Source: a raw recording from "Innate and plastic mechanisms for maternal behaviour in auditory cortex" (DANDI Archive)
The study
The authors image calcium in neurons of the auditory cortex of female mice while playing tones, pup distress calls and calls morphed in tempo. They ask how much of the cortex's sensitivity to pup calls is innate, and how experience with pups and oxytocin shape it.

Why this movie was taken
It is one of many recordings in a collection comparing sound responses across animals and conditions; it was not chosen for what it shows. The mouse is a C57BL/6 virgin female imaged in vivo 24 h after her first pup retrieval. Earlier, during co-housing with a mother and litter, slowed calls were played while her oxytocin neurons were inhibited with halorhodopsin. In this recording prototypical calls (most common interval between syllables; j5b, j6b) and a non-prototypical call (j1a) were played; sound times are not stored. Single grey two-photon panel: synapsin-driven GCaMP6f in neurons, brighter when calcium rises with firing. The clip is 232 frames at about 3.9 per s (0 to 59.14 s), an excerpt from raw frames 449-682 of 1220. It has a 3-frame (0.8 s) running mean, slight spatial smoothing, fixed contrast and 1.5-fold enlargement, so brief events are blurred. No motion or bleaching correction; scale not recorded; orientation may be rotated or mirrored.

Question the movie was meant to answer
Do neurons in this field change brightness while pup calls are played, which ones, and when?

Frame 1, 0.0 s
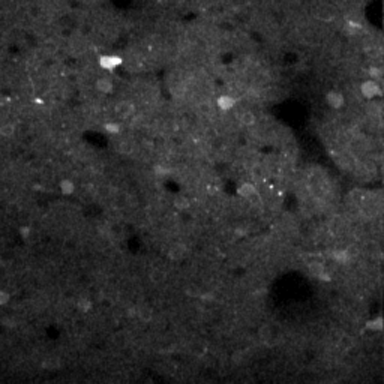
The field is auditory cortex in a living mouse, where neuron cell bodies sit in a dense mesh of dendrites and axons. GCaMP6f fills these neurons: spikes open voltage-gated calcium channels, calcium binds the sensor, and fluorescence rises within tens to hundreds of milliseconds, then decays more slowly. Sound reaches this circuit through the thalamus, and local excitation and inhibition normally keep cortical responses sparse and brief. The recording asks which of these cells respond to pup calls at typical and altered tempo, a day after the female's first retrieval.

At this moment most neurons look quiet. Many are faint rings, with sensor in the cytoplasm and little in the nucleus, barely above the diffuse glow of the neuropil. A few somata are evenly filled, probably because sensor has entered the nucleus, as happens with strong expression, so their brightness need not mean firing. One compact cell is far brighter than the rest; it could be active, overloaded with sensor or unhealthy, and a single frame cannot decide. Small bright spots may be cut neurites or autofluorescent granules. Blood vessels exclude the sensor and appear as dark branches and round profiles, while some smaller dark gaps may be unlabelled cells. Only changes over time will reveal responses.

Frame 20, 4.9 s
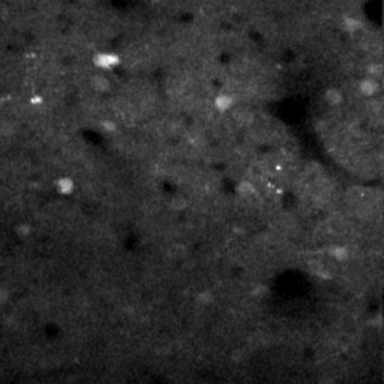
One neuron fires strongly while most of its neighbours show no comparable response, which fits sparse cortical activity. This evenly filled cell, dim until 0.8 s, is bright by 1.5 s, and its rim and the stubs of its dendrites light up before its centre. By 2.6 s the centre has caught up. Spikes probably opened calcium channels in the soma and proximal dendrites, and calcium then spread into the nucleus, where sensor also seems to be present. The dendrites fade sooner, as expected of thin processes that clear calcium quickly, while the soma stays bright through 4.1 s, suggesting a burst or slow nuclear decay. Its dimming at 4.9 s is partly uncertain because the tissue has shifted and blurred.

The brightest cell hardly changes, which favours high resting calcium or sensor overload, although display saturation could hide activity. A small spot among the puncta brightens from 3.3 s, perhaps a neurite. Without sound times, a call response cannot be distinguished from spontaneous firing.

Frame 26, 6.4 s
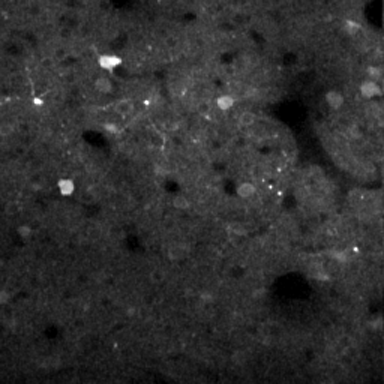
Dendrites among the cell bodies probably take in calcium as the brain settles from the shift at 4.9 s. From 5.4 s slender processes appear, converging near a bright spot; they are clearest at about 5.9 s and dimmer by 6.4 s, while the spot stays bright. Refocusing may help expose them, since ring-shaped somata and vessel edges sharpen at 5.4 s, but the branches fade while those landmarks hold, so calcium clearance explains their loss better. The spot may be a dendritic trunk crossing the plane, with branches of a neuron whose soma lies at another depth; thin branches would clear calcium faster than a thicker trunk.

Another spot flashes far away, near the large round vessel, and the beaded structure at the opposite edge shows a thin process by 6.4 s as the first branches fade, which suggests separate activity.

The neuron that fired near 1.5 s probably fires again, more weakly: its soma dims to 5.1 s, then regains brightness through 6.1-6.4 s, rim before centre. Some of that gain is refocusing. No call response can be claimed.

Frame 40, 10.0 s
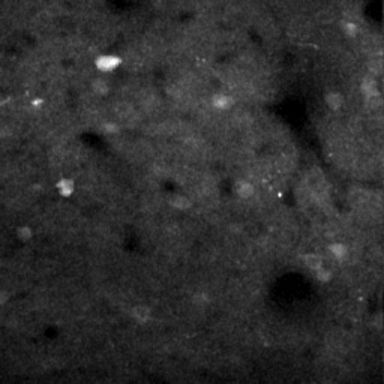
A second neuron fires briefly, beside a small dark vessel profile below the middle of the field. Its rim, faint at 8.2 s, is bright by 8.7 s, and a long thin process lights up with it while neighbouring somata hold steady. That pairing fits action potentials admitting calcium into the soma and probably a dendrite. By 9.5 s the process has faded and the dimmer soma looks more evenly filled, consistent with faster clearance from thin processes and some slower nuclear calcium or sensor signal.

The earlier branches and their central spot fade by 7.7 s while ring-shaped somata and vessels stay in focus, as clearing calcium predicts. Other spots and a curved neurite near the large vessel appear and fade at different times, suggesting separate neurites rather than one synchronous volley.

At 10.0 s the tissue shifts in depth, so the faint soma newly visible in the lower field cannot be called active. No call response can be assigned.

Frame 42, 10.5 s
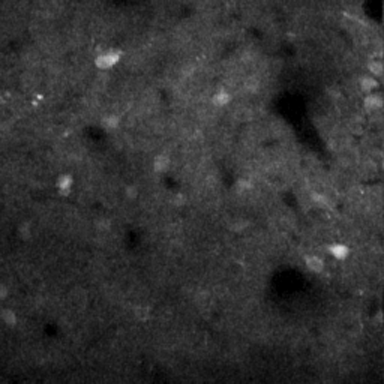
The brain is moving through the focal plane, so cortex at a slightly different depth replaces much of what was in view. Between 10.0 and 10.5 s the large branching vessel changes its cross-section, the bright spot and puncta in the neuropil near it vanish, and a group of somata comes into view at its far side. Another soma emerges beside the small vessel near the middle. Cells and vessels changing together within half a second fit tissue displacement, probably from body movement or a postural shift, far better than simultaneous firing.

The brightest cell dims and shows processes at its edge, as expected if the plane now cuts it off-centre; this is not evidence of falling calcium. The soma beside the large round vessel brightens steadily. It is the best candidate for a calcium rise, but its neighbours also change shape, so it may simply be coming into focus. Neither a response to a call nor its absence can be read from this interval.

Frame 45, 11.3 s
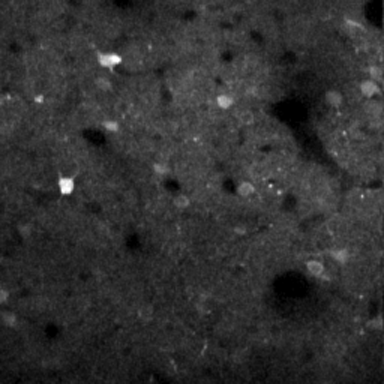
The compact neuron that fired near 1.5 s probably bursts again while the cortex settles back toward its earlier depth. Its soma, dim before the shift and smeared at 10.5 s, is intense by 11.3 s, about twice its brightness at 8.7-9.2 s, and thin dendrites stand out at its corners from 11.0 s. Refocusing alone should only restore the earlier level, so spikes admitting calcium fit better.

The persistently brightest cell, by contrast, dimmed with the shift and now returns to about its former level, so its dimming was loss of focus. From 10.8 s puncta reappear in the neuropil near the large branching vessel, and by 11.3 s that vessel has regained a longer branch.

The candidate soma beside the large round vessel fades from 10.5 to 11.3 s, in step with the tissue's return, which weakens the case for firing. Its neighbour resolves into a ring that stays brighter than before the shift, through focus or a calcium rise of its own. No call response can be separated from movement.

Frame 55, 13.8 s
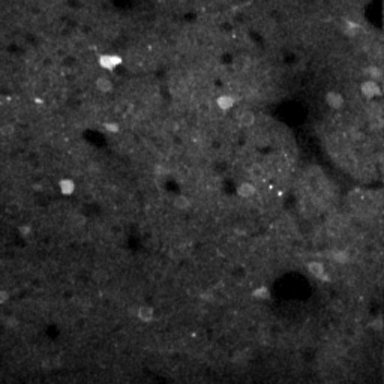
The compact neuron clears calcium after its burst. Its corner dendrites fade first and are mostly lost by 13.1 s, while its soma dims steadily through 13.8 s, with a decay time of about 3 s. The upper bright cell with short processes, the small soma between them and the adjacent vessel stay comparatively stable, so focus alone explains this poorly. The dendrite-first decay repeats that of the first burst in the same neuron.

A soma hugging the large round vessel probably fires as well. It appears at 12.0 s, peaks near 12.8 s at almost three times its earlier brightness, and has begun to dim by 13.8 s. The tissue is nearly still throughout, which favours calcium over drift.

A ring-shaped neuron in the lower field is inconspicuous at 12.5 s, bright at 13.1 s with a short process, and dimmer by 13.8 s, which fits another brief transient. Beaded neurites there appear around 12.0 s and fade before it brightens. These staggered events, within about a second of each other, cannot be assigned to a call.

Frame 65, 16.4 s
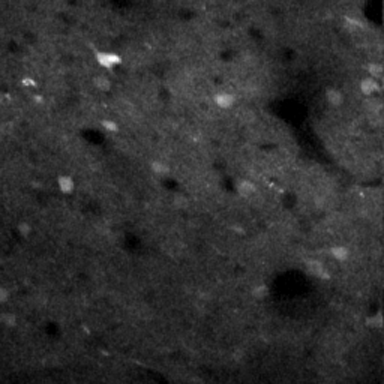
A small structure near the bright puncta at one edge of the field shows a probable calcium rise. It is absent at 14.6 s, a faint arch at 15.1 s and bright by 15.6-15.9 s, while nearby somata and vessels hold steady. Its size suggests a neurite or the grazed edge of a cell, and without a visible soma its source remains unknown.

Elsewhere, a branching neurite beside the small dark vessel in the lower middle lights up at 14.6-15.1 s and fades by 15.9 s, probably a dendrite clearing calcium. The compact neuron dims further, and the lower ring-shaped cell fades away by 15.6 s, which supports the earlier reading of both as transients.

By 16.4 s the brain has moved again: the large vessel changes outline and the capillary beside the brightest cell disappears. The arch's new ring-like shape, and somata gaining brightness near the middle vessel and large round vessel, may therefore reflect depth. These staggered events cannot be tied to a call.

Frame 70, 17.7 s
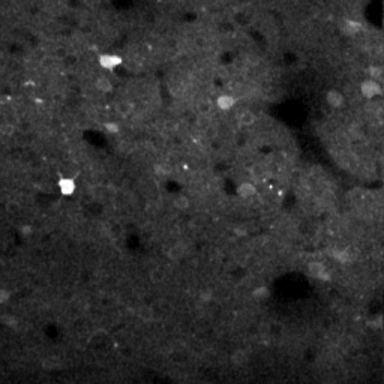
The compact neuron probably fires another burst while the brain settles back toward its earlier depth. Its soma begins to brighten by 16.6 s; by 16.9-17.2 s its rim and two thin dendrites stand out around a dimmer centre, which fills in by 17.4-17.7 s. Some of the early sharpening comes from refocusing, since a capillary and ring-shaped somata also reappear by 17.2 s. The soma then keeps brightening while those landmarks hold steady, which favours spikes admitting calcium near the membrane, with nuclear signal following. This rim-first sequence strengthens the view that the 11.3 s brightness was firing. Display saturation hides the peak.

Near a small dark vessel in the middle, a punctum emerges at 17.4 s and is bright by 17.7 s, possibly a neurite calcium rise.

Cells that gained brightness at 16.4 s beside the middle and large round vessels now fade, supporting a depth effect there. Repeated firing in one neuron could be spontaneous or sound-driven; without sound times, neither can be chosen.

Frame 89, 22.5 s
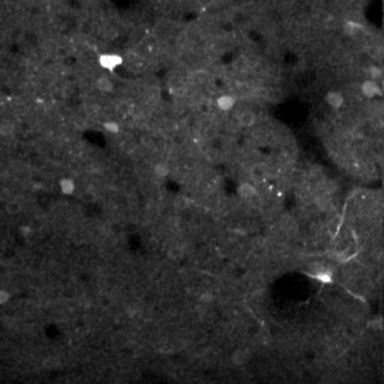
Two neurons fire strongly, almost together, at the end of this interval. Beside the large round vessel only dim somata lie at 21.8 s; a compact soma brightens from 22.0 s and is intense by 22.5 s, with processes along the vessel wall and away from it. The upper, persistently bright cell starts to rise at 22.3 s and by 22.5 s is markedly brighter, with long thin dendrites extending from it. The tissue is nearly still, so spikes carrying calcium into somata and processes explain both better than focus. The upper cell is therefore a responsive neuron, not merely one overloaded with sensor. Curved neurites farther off light up with them but cannot be traced to either soma. Onsets within about 0.3 s suggest shared input.

The compact neuron that burst at 17.7 s, by contrast, clears calcium. Its dendrites are lost by about 19.2 s and its soma dims steadily through 22.5 s, mostly against stable landmarks. The punctum near the middle vessel peaks around 18.4 s and fades by 20.0 s, a probable neurite transient. Without sound times, the paired event cannot be called a call response.

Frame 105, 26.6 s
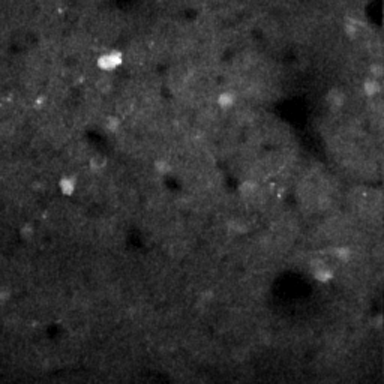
The compact neuron probably fires another burst as two others recover from theirs. The compact soma is dim through 23.8 s; by 24.6 s its rim and two thin dendrites are bright around a dimmer centre, which partly fills by 25.3-25.9 s as the dendrites fade. Vessels and neighbouring somata hold steady, so spikes admitting calcium at the membrane, with delayed nuclear signal, explain this better than focus. Beads below it brighten at 25.3-25.9 s, probably a neurite of unknown origin.

In the vessel-side neuron, the processes are weaker at 23.3 s and almost gone by 23.8 s, while the soma dims more slowly through 25.9 s. The upper bright neuron peaks near 23.0 s and its long dendrites fade by about 24 s, yet its soma stays well above its earlier level, so its calcium clears slowly or firing continues; saturation hides the detail. The farther curved neurites fade alongside.

By 26.6 s the brain has shifted again: the upper cell loses its processes and a ring-shaped soma appears below a small vessel. The compact cell's dimming there is therefore ambiguous, and no burst can be tied to a call.

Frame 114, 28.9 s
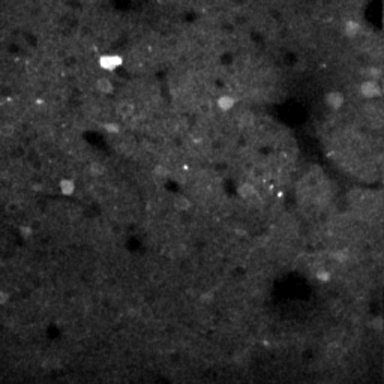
The tissue settles back toward its earlier depth while a neurite near the middle vessel probably undergoes a calcium transient. A capillary and ring-shaped somata sharpen by 27.6-28.2 s, which marks the return. The small punctum is absent at 27.4 s, faint at 27.6 s, intense by 28.2-28.7 s and slightly weaker at 28.9 s, peaking while nearby vessels hold fairly steady. It may be the same structure that lit up near 17.7 s, perhaps a dendrite crossing the plane. A fainter punctum nearby rises and fades earlier.

The ring-shaped soma below the small vessel may also have fired: a thin process is visible at 27.4-27.6 s as its centre fills, then is lost by 28.2 s before the soma fades. Continued settling could produce part of this.

The compact neuron dims gradually through 28.9 s, remaining evenly filled without its dendrites. This supports calcium clearance after the burst at 24.6 s. No call response can be assigned.

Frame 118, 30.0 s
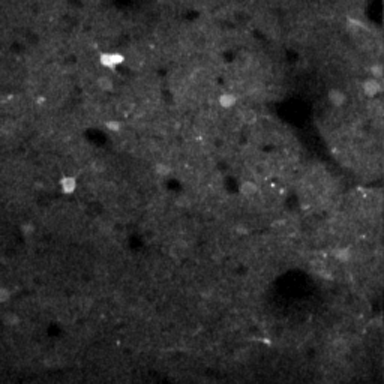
The brain moves through the focal plane again, and the compact neuron probably begins another burst during the shift. Between 29.2 and 29.7 s the tissue blurs. By 30.0 s the large branching vessel has a thicker limb, the capillary below the compact cell is gone, and a slender process replaces a soma near the far vessel, so cortex at another depth is now in view. The compact soma, evenly filled through 29.4 s, then gains a bright rim, a darker centre and thin dendrites. This repeats its earlier rim-first pattern and fits calcium entering near the membrane before the nucleus. A cut through a different level could also expose the dendrites and nucleus, so dendrite-first decay is needed to confirm firing.

The punctum near the middle vessel splits and fades, and the soma beside the large round vessel loses its compact outline. Neurites in the lower field brighten by 29.7 s. Depth change alone could explain all three, so no call response can be assigned.

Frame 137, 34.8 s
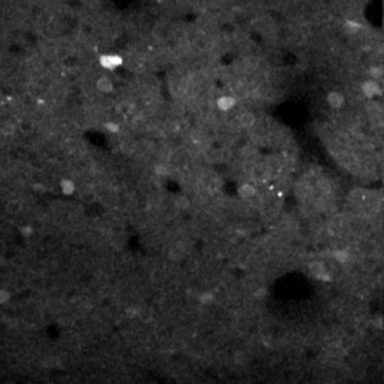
The compact neuron now clears calcium, which supports the burst suspected at 30.0 s. Its centre fills in by 30.7 s while the soma stays bright. Its dendrites are nearly lost by 31.5 s, and the evenly filled soma then dims gradually through 34.8 s. This is the dendrite-first recovery the previous note required, with thin processes clearing faster than the soma and probably a slower nuclear signal. The decline continues from 32.3 s against fairly steady vessels and neighbouring somata, so focus alone explains it poorly.

The brain mostly resettles early in this interval: ring-shaped somata sharpen by 30.7 s, and the capillary below the compact cell is visible again by 32.3 s. The bright lower neurite persists at 30.7 s but largely fades by 31.5 s, which could be calcium clearance or loss of focus. A lower-middle soma shows a small bright point beside it at 33.3-34.1 s, then dims, at most a weak transient. Repeated bursting in one neuron is clear, but its relation to calls remains unknown.

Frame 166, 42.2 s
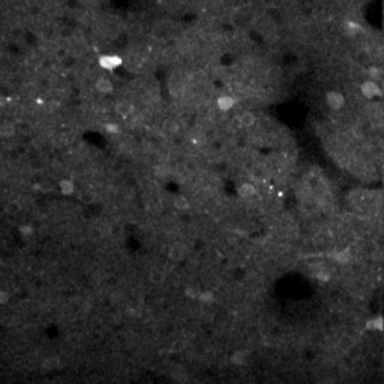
Several parts of the network become active within about a second of one another near 40 s. The compact neuron, almost recovered by 39.4 s, fires a smaller burst: its rim is bright at 39.7-40.5 s around a dimmer centre, a thin dendrite stands out at 39.9-40.2 s, and the soma then clears calcium through 42.2 s. A slight tissue movement coincides, but the rim-first rise and the dendrite favour spikes.

A neuron cut by the edge of the field, beyond the large round vessel, probably starts firing next. It is inconspicuous through 39.9 s, rises from about 40.2 s, and by 41.0 s its soma and a short process are bright; both are a little weaker at 42.2 s. Nearby vessels keep their outlines, so calcium entry explains this better than movement.

Neurites light up too: a curved one above the round vessel near 38 s, then beads at the far edge of the field at 39.7 s, and a branched process with a central spot at 40.5 s, dimmer by 42.2 s. The near-coincidence could reflect shared input or a change of brain state, but cannot be tied to a call.

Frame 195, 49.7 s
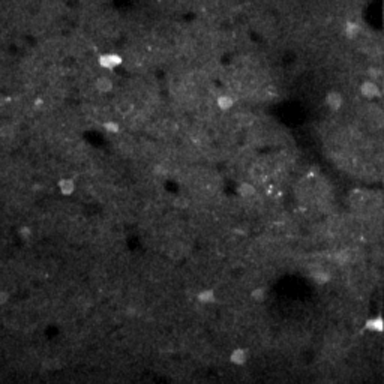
Activity spreads through several neurons in turn. Near 43 s two somata probably fire together: one across the large branching vessel brightens around its rim, and one hugging the large round vessel more than doubles in brightness. Both rise from about 42.5-42.8 s, slightly before a small tissue shift, and fade by 44 s. The edge neuron steps up at about the same time and again toward 48.4-49.2 s, so it probably fires in repeated bursts.

A neuron in the lower middle bursts near 47.1 s: its soma brightens with a thin branching process reaching toward the round vessel. The process is gone by 48.4 s while the soma stays bright, the familiar dendrite-first recovery. Another soma below it climbs from about 47.1 s to a peak near 49.2 s.

The compact neuron, which had sunk to its dimmest level, fires again from 48.6 s, with a bright rim and a thin dendrite at 48.9-49.4 s while the tissue is still fairly steady. By 49.7 s the brain has begun to move, and the soma beside the round vessel and new puncta change with depth. The clusters near 43 s and 47-49 s could reflect shared input, but cannot be tied to a call.

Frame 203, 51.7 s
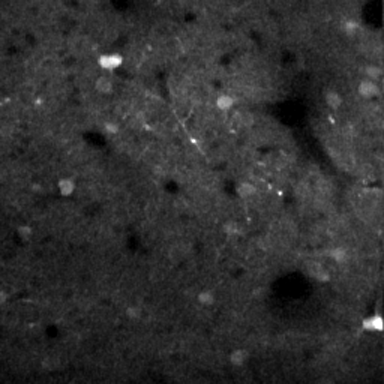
A branching neurite in the middle of the field probably takes in calcium at the end of this interval. Its central spot is bright by 51.5 s, and by 51.7 s a long process runs through it with a side branch. Vessels and somata barely change between those frames, favouring calcium entry, although other fine neurites emerge too and a small depth change could help expose them. It follows the same course as the neurite that lit near 40.5 s, with the same central spot, so this is probably one dendrite active twice.

The compact neuron dims to 50.2 s, then its rim and a thin dendrite brighten again at 50.4-50.9 s before it becomes more evenly filled by 51.7 s. This fits a second burst soon after the one near 49 s, but the tissue moves at the same moment, so depth may contribute. The two lower-middle somata dim, consistent with calcium clearing after their activity near 47-49 s. The edge neuron weakens to about 50.7 s and brightens again by 51.7 s with its process, which suggests renewed firing, again with some movement. None of this activity can be tied to a call.

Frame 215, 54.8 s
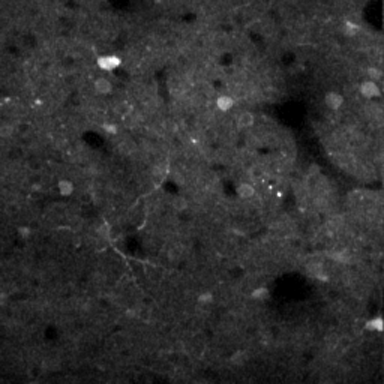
Two branching processes light up together beside the small dark vessels in the lower middle, probably as dendrites take in calcium. They are barely visible at 54.3 s and bright along much of their length by 54.8 s, while vessels and ring-shaped somata hold their outlines, so movement explains this poorly. They could be branches of one neuron whose soma lies at another depth, or two neurons sharing input. Back-propagating spikes or a local dendritic spike could open their calcium channels; the frames cannot separate these.

The middle neurite is strongest at 52.2 s, fades along its length by 53.3 s and leaves only its central spot. Faster clearance from thin branches fits, but the tissue resettles at the same time, with a vessel limb and somata sharpening. A soma emerging beside the large round vessel by 53.3 s probably reflects that depth change too. The edge neuron loses its process and shrinks in bright area by 54.8 s, perhaps clearing calcium at last. No call response can be assigned.

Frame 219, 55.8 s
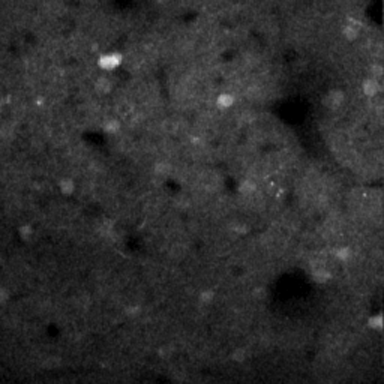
The two branching processes in the lower middle probably begin clearing calcium, but brain movement soon hides the rest of their recovery. Both are still bright at 55.0 s. The upper one then weakens first, while the lower one stays traceable through 55.6 s, and only short fragments of each remain at 55.8 s. A fade within about a second suits thin dendrites, whose large surface relative to volume lets pumps remove calcium quickly. The unequal fading could mean separate calcium loads, or branches leaving the plane at different times.

The tissue is shifting from about 55.3 s: ring-shaped somata lose their outlines, the bright puncta near the large vessel rearrange, and that vessel's limb broadens. The soma on one side of the large round vessel fades while another beyond its opposite side becomes more compact, a swap that depth change explains better than firing. The edge neuron's further dimming is therefore ambiguous, and no call response can be assigned.

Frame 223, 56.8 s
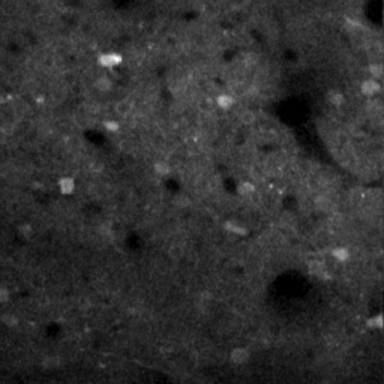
The compact neuron probably begins another burst as the brain settles into a different depth. Its soma is dim and evenly filled at 55.8 s, gains little by 56.1 s, then brightens steadily from 56.3 to 56.8 s, with a slightly brighter rim at 56.6 s. The small soma beside the nearby vessel sharpens mainly by 56.3 s and then holds steady, so refocusing alone explains the later rise poorly. Spikes admitting calcium at the membrane fit better, although no long dendrites light up as in its stronger bursts; a slow decay would help confirm it.

Most other changes follow the tissue movement. Ring-shaped somata regain outlines, the upper bright cell shows a short process again, and the soma beyond the large round vessel becomes more compact. An elongated soma or process in the middle appears gradually, so depth and calcium cannot be separated there. The last fragments of the two lower branching processes disappear, through clearance or loss of focus. No call response can be assigned.

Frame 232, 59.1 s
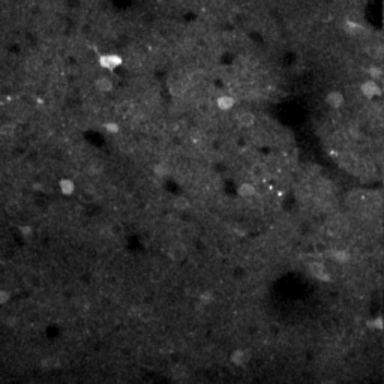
The compact neuron completes another burst and begins to recover, confirming the one suspected at 56.8 s. Its rim is brighter at 57.3-57.6 s around a slightly dimmer centre, and a corner dendrite emerges by 57.6 s, so this burst does reach a dendrite. The dendrite is gone by 58.4 s, and the evenly filled soma dims through 59.1 s while the small soma and vessel nearby stay steady, consistent with slower somatic and nuclear clearance. Its cup-shaped neighbour, the soma that brightened near 27 s, does so more weakly at 57.3-57.6 s and fades by about 58.4 s.

The lower of the two lower-middle somata probably fires a second, smaller transient: it brightens to a peak near 57.9 s and dims as the tissue steadies, although depth may have helped its rise. A branching neurite beside the lower small vessel appears at 57.3 s and is lost by 58.4 s, probably a dendritic calcium event. Meanwhile the tissue resettles: puncta return near the large vessel and its limb broadens, so fading of the elongated middle structure may be depth.

The movie shows neurons changing brightness, one repeatedly, but without sound times none can be called call-responsive.

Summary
Auditory cortical neurons turn sound and local input into spikes. Each burst opens calcium channels and brightens GCaMP6f, and the cell then clears the calcium over seconds. Over 59 s activity was sparse: most somata stayed near baseline. One compact neuron was the exception, with bursts near 1.5, 11, 17, 24.6, 30, 40, 49 and 57 s, and weaker or movement-clouded rises near 6 and 50.5 s. In most of these its rim and dendrites brightened before its centre, and its dendrites faded first. Near 22.5 s a neuron beside the large round vessel and the persistently brightest upper neuron fired almost together, both with lit dendrites; the upper one took about 10 s to recover. Brief somatic transients followed one another elsewhere, near 8.7, 12.8 and 13.1 s, in two somata together near 43 s, and in lower-middle neurons near 47-49 s. An edge neuron, which faded over the first 5 s, rose in steps from about 40 s, stayed bright beyond 52 s and then recovered. Isolated neurites also flashed, including at 51.7 and 54.8 s. The brain repeatedly moved through the focal plane, notably near 5, 10.5, 16.4, 26.9, 30, 50.5 and 56 s, imitating or hiding some changes.

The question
The movie answers this partly. Some neurons do change brightness, and several can be named and timed. The compact neuron is dim at 0.0 s, intense with dendrites at 11.3 s, and bright but evenly filled at 59.1 s as it recovers from its last burst. The upper and vessel-side neurons fire near 22.5 s in nearly still tissue. The edge neuron and two lower-middle somata are much brighter at 49.7 s than at 0.0 or 59.1 s, although vessels and landmark somata look similar, which favours calcium over depth. Whether any change follows a pup call, or differs between prototypical and non-prototypical calls, cannot be answered: sound times are missing, one excerpt gives no trial averages, and movement is uncorrected. Near-coincident events, such as those at 22-23, 42.5-43.3 and 47-49 s, are candidates for shared input and no more.

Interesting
1. The compact neuron bursts repeatedly, often 6-10 s apart, and keeps doing so in two other recordings of this same field, one with prototypical and one with morphed calls. That argues against a response confined to one call type. Several bursts begin within about a second of tissue movement, but those near 1.5, 24.6 and 48.6 s begin with little, and in this clip the association is not clearly above chance. It could follow sounds, arousal or its own excitability. In mouse visual cortex most VIP interneurons respond to running (PMC5030095), whereas movement reduced sound-evoked spiking in auditory cortex (PMC6751373); its cell type here is unknown. Aligning motion-corrected traces to sounds and movement, with cell-type labelling, would test this.

2. Calcium reaches its rim before its centre: in most bursts the rim-to-centre ratio rises at onset and falls over the next second or two. Delayed nuclear calcium could link bursts to gene expression, perhaps relevant to learning about pups. I am fairly sure of the sequence, less sure that the centre reports the nucleus, and depth shifts hide it at 11 s. Fast volumetric imaging with nucleus-targeted and nucleus-excluded sensors would test it.

3. Dendrite-like branches light up without a visible active soma, most clearly the pair at 54.8 s, and one middle branch does so twice, near 40.5 and 52 s. These could be local dendritic spikes or back-propagating spikes from somata at other depths. I am fairly sure of the transients and unsure of their origin. Sparse labelling with simultaneous imaging of soma and dendrite would separate them.

